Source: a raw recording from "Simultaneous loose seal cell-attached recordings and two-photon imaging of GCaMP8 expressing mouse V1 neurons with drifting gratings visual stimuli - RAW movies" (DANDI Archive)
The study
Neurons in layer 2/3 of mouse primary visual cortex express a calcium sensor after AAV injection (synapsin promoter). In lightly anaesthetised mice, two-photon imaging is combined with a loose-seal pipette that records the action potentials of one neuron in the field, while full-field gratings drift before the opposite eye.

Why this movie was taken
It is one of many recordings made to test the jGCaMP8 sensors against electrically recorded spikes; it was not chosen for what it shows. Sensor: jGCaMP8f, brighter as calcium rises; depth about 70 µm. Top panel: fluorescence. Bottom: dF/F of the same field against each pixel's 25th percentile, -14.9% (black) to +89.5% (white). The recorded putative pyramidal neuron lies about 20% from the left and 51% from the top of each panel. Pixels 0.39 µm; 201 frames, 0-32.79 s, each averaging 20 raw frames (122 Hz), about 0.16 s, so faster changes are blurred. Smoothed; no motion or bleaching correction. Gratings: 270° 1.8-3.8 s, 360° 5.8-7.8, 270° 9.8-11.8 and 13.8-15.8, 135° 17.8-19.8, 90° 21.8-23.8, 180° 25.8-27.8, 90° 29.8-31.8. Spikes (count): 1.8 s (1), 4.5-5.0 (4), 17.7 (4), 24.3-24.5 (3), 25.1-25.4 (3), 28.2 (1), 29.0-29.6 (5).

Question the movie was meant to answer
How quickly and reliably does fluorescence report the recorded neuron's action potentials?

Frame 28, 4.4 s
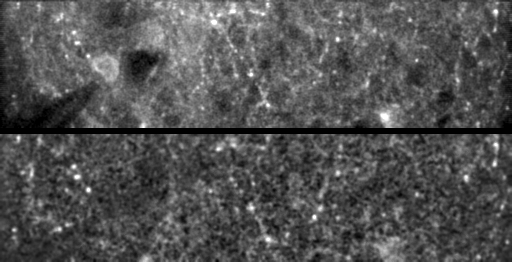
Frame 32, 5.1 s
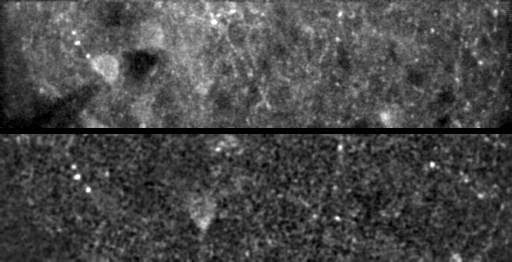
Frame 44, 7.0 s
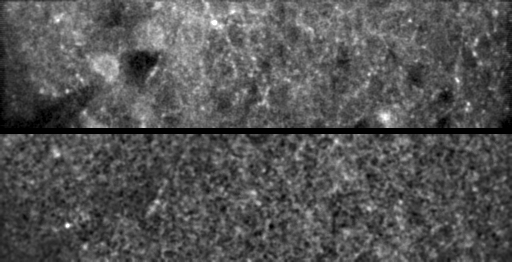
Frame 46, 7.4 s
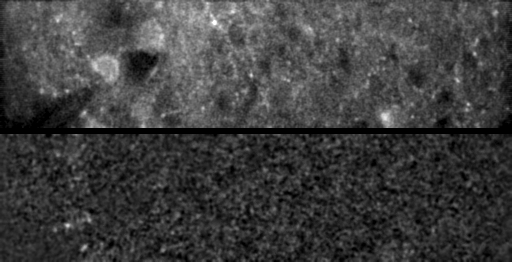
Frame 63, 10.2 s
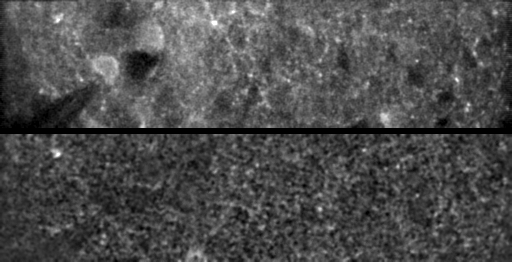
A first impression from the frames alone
The same field-wide set of neurites lights up in two blanks 24 s apart, each about 1.2-1.3 s after a grating ends and each as the recorded neuron fires. Seen: at 5.1 and 29.0 s the dF/F frames share the three-puncta row, the upper-margin patch, a vertically aligned pair of far mid-field puncta and a far-half punctum, at matching positions. The gratings ended at 3.8 and 27.8 s. The pipette records spikes at 4.5-5.0 and 29.0-29.6 s. A partial version may occur near 25.2-25.6 s: the row climbs, the upper-margin patch is faint, spikes fall at 25.1-25.4 s and the grating ended at 23.8 s. It is not evident in the sampled frames at 8.4-9.3, 13.1, 16.7 or 21.5 s. Inference: a recurring spontaneous or rebound assembly that includes or drives the recorded neuron. A return to the same focal plane could also reveal the same structures, although electrically recorded spikes cannot come from refocusing. Replay of cortical ensembles is known in general, so the new part would be the link to offset and to this cell.

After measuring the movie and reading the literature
A bouton string recurs, not a field-wide assembly
In one movie of a lightly anaesthetised mouse, a short string of bright spots beside the recorded neuron, with a patch and a few other spots, was active after three of seven gratings; the rest of the field did not repeat clearly beyond chance, and the neuron could fire while the string stayed dark.

Two decisive tests, traces at 122 Hz and other movies of this cell, could not be run. What follows is one field and two episodes.

The named spots do return. After registration (shifts within 0.72 px), three puncta beside the soma, an upper patch, a mid-field pair and a far punctum brighten at the same pixels at about 5 and 29 s, mostly by 30-60% dF/F against noise of 5-8%. They rise in fluorescence before any baseline division too, so the dF/F display did not create them. Averaging 20 raw frames could hide order and make separate events look simultaneous; it could not create matching positions. Focus does not explain them.

The field as a whole does not clearly return. Of 133 spots, 8 are active in both episodes against 5.2 expected; without row and patch, 4 against 3.7. That residual is below p = 0.05 in 0 of 9 settings (lowest 0.052); with row and patch it is in 4 of 9. The same kind of test finds strong recurrence in another mouse (33 against 12.8). Episode 1 resembles 24-25 s more than 29 s.

The secure repeat is row plus patch, r = 0.85-0.93. One axon is the simplest reading but is inferred: 135 of 5924 distant spot pairs correlate as strongly outside the episodes. It is not the recorded cell's dendrite: at 17.7 s the soma and another neurite spot light up and the row stays dark.

The offset link fails: the row is silent after 4 of 7 offsets, including 2 of 3 identical 270 degree gratings. The spike link is weak. In its favour, r = 0.66, or 0.46 after removing neuropil and population signal, and the row leads the soma in 2 of 2 episodes. Against it, 10 of 21 spikes fall in row-on time (p = 0.085), 17 spots follow the soma better, and around 25 s the row mostly follows the spikes.

Shared cortical activity is a likely but partial cause: the three blanks with row activity have the highest neuropil, yet the row joins only 7 of 15 high-neuropil bouts. No cause or synapse was tested.

In five other movies blank-period sets recur in three, without a consistent tie to spikes. The source paper, in passages read, analyses only the recorded cell. Recurring assemblies and raised correlations under isoflurane are known (PMC9534770, PMC4338011). This is a bouton-scale case of that kind.

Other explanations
1. Recurrent spontaneous or rebound assembly including or driving the recorded cell, about 15%. For: row precedes the soma's half maximum in 2 of 2 episodes (3.93 vs 4.43 s; 28.69 vs 29.35 s); partial r=0.46; overlap with the row included is below 0.05 in 4 of 9 settings. Against: without row and patch 0 of 9; 4 of 7 offsets silent; row silent at 17.7 s and flat just before the 24.3 s spikes; in the third bout row activity mostly follows the 25.1-25.4 s spikes (above 25% from 25.4 s).
2. The row as a presynaptic input that helps drive this cell, about 10% (overlaps with 1 and with the best explanation). For: it lies beside the soma and starts first in two episodes. Against: not needed for firing; 0.16 s bins are too coarse for a synaptic test.
3. The cell's own dendrite, below 5%: the 17.7 s dissociation and the start before the spikes.
4. Refocusing or motion, below 3%.
5. Direction-tuned offset response, below 5%: 270 degrees 1 of 3; 180 degrees shown once.

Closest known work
Nearest opened: PMC9534770 (passages): under light isoflurane, ongoing and sound-evoked cortical assemblies are highly similar, and ongoing ones fall into recurring groups. Same: recurrence under anaesthesia. Differs: auditory cortex, somata, many events.
PMC4338011 (opened, passages): mouse V1, two-photon, isoflurane; spontaneous correlations between cells rise under anaesthesia. Differs: somata, OGB.
Left as new: only that a bouton string beside an electrically recorded cell can be watched re-firing, in one field, without a shown link.
Abstracts only: PMC8376248, V1 L2/3 ensembles recur over weeks, awake; PMC5519560, coherent stimulus-independent neuropil modulation in V1; PMC12488484, boutons on one branch can diverge, a caution for grouping boutons into axons.

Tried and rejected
Tests that could not be run: traces at 122 Hz, other movies of this cell, anatomical tracing. Focus and motion: rejected. Field-wide replay: not supported. The overlap measure has a positive control: movie 837, 33 shared spots against 12.8, p about 1e-16. Frame-pair correlation: the two episodes reach 0.56 (99th percentile of single pairs, but the maximum of a block), below other pairs such as 23.0/32.0 s (0.66) and 4.9/25.4 s (0.65). Spot traces there and in checks are smoothed over 4 frames, which raises correlations. Offset locking and own dendrite: rejected. My first wording, that one axon is shown by its correlation and that high neuropil explains the bouts, was narrowed after a check. The p=0.006 row-soma values rest on about three slow bouts.

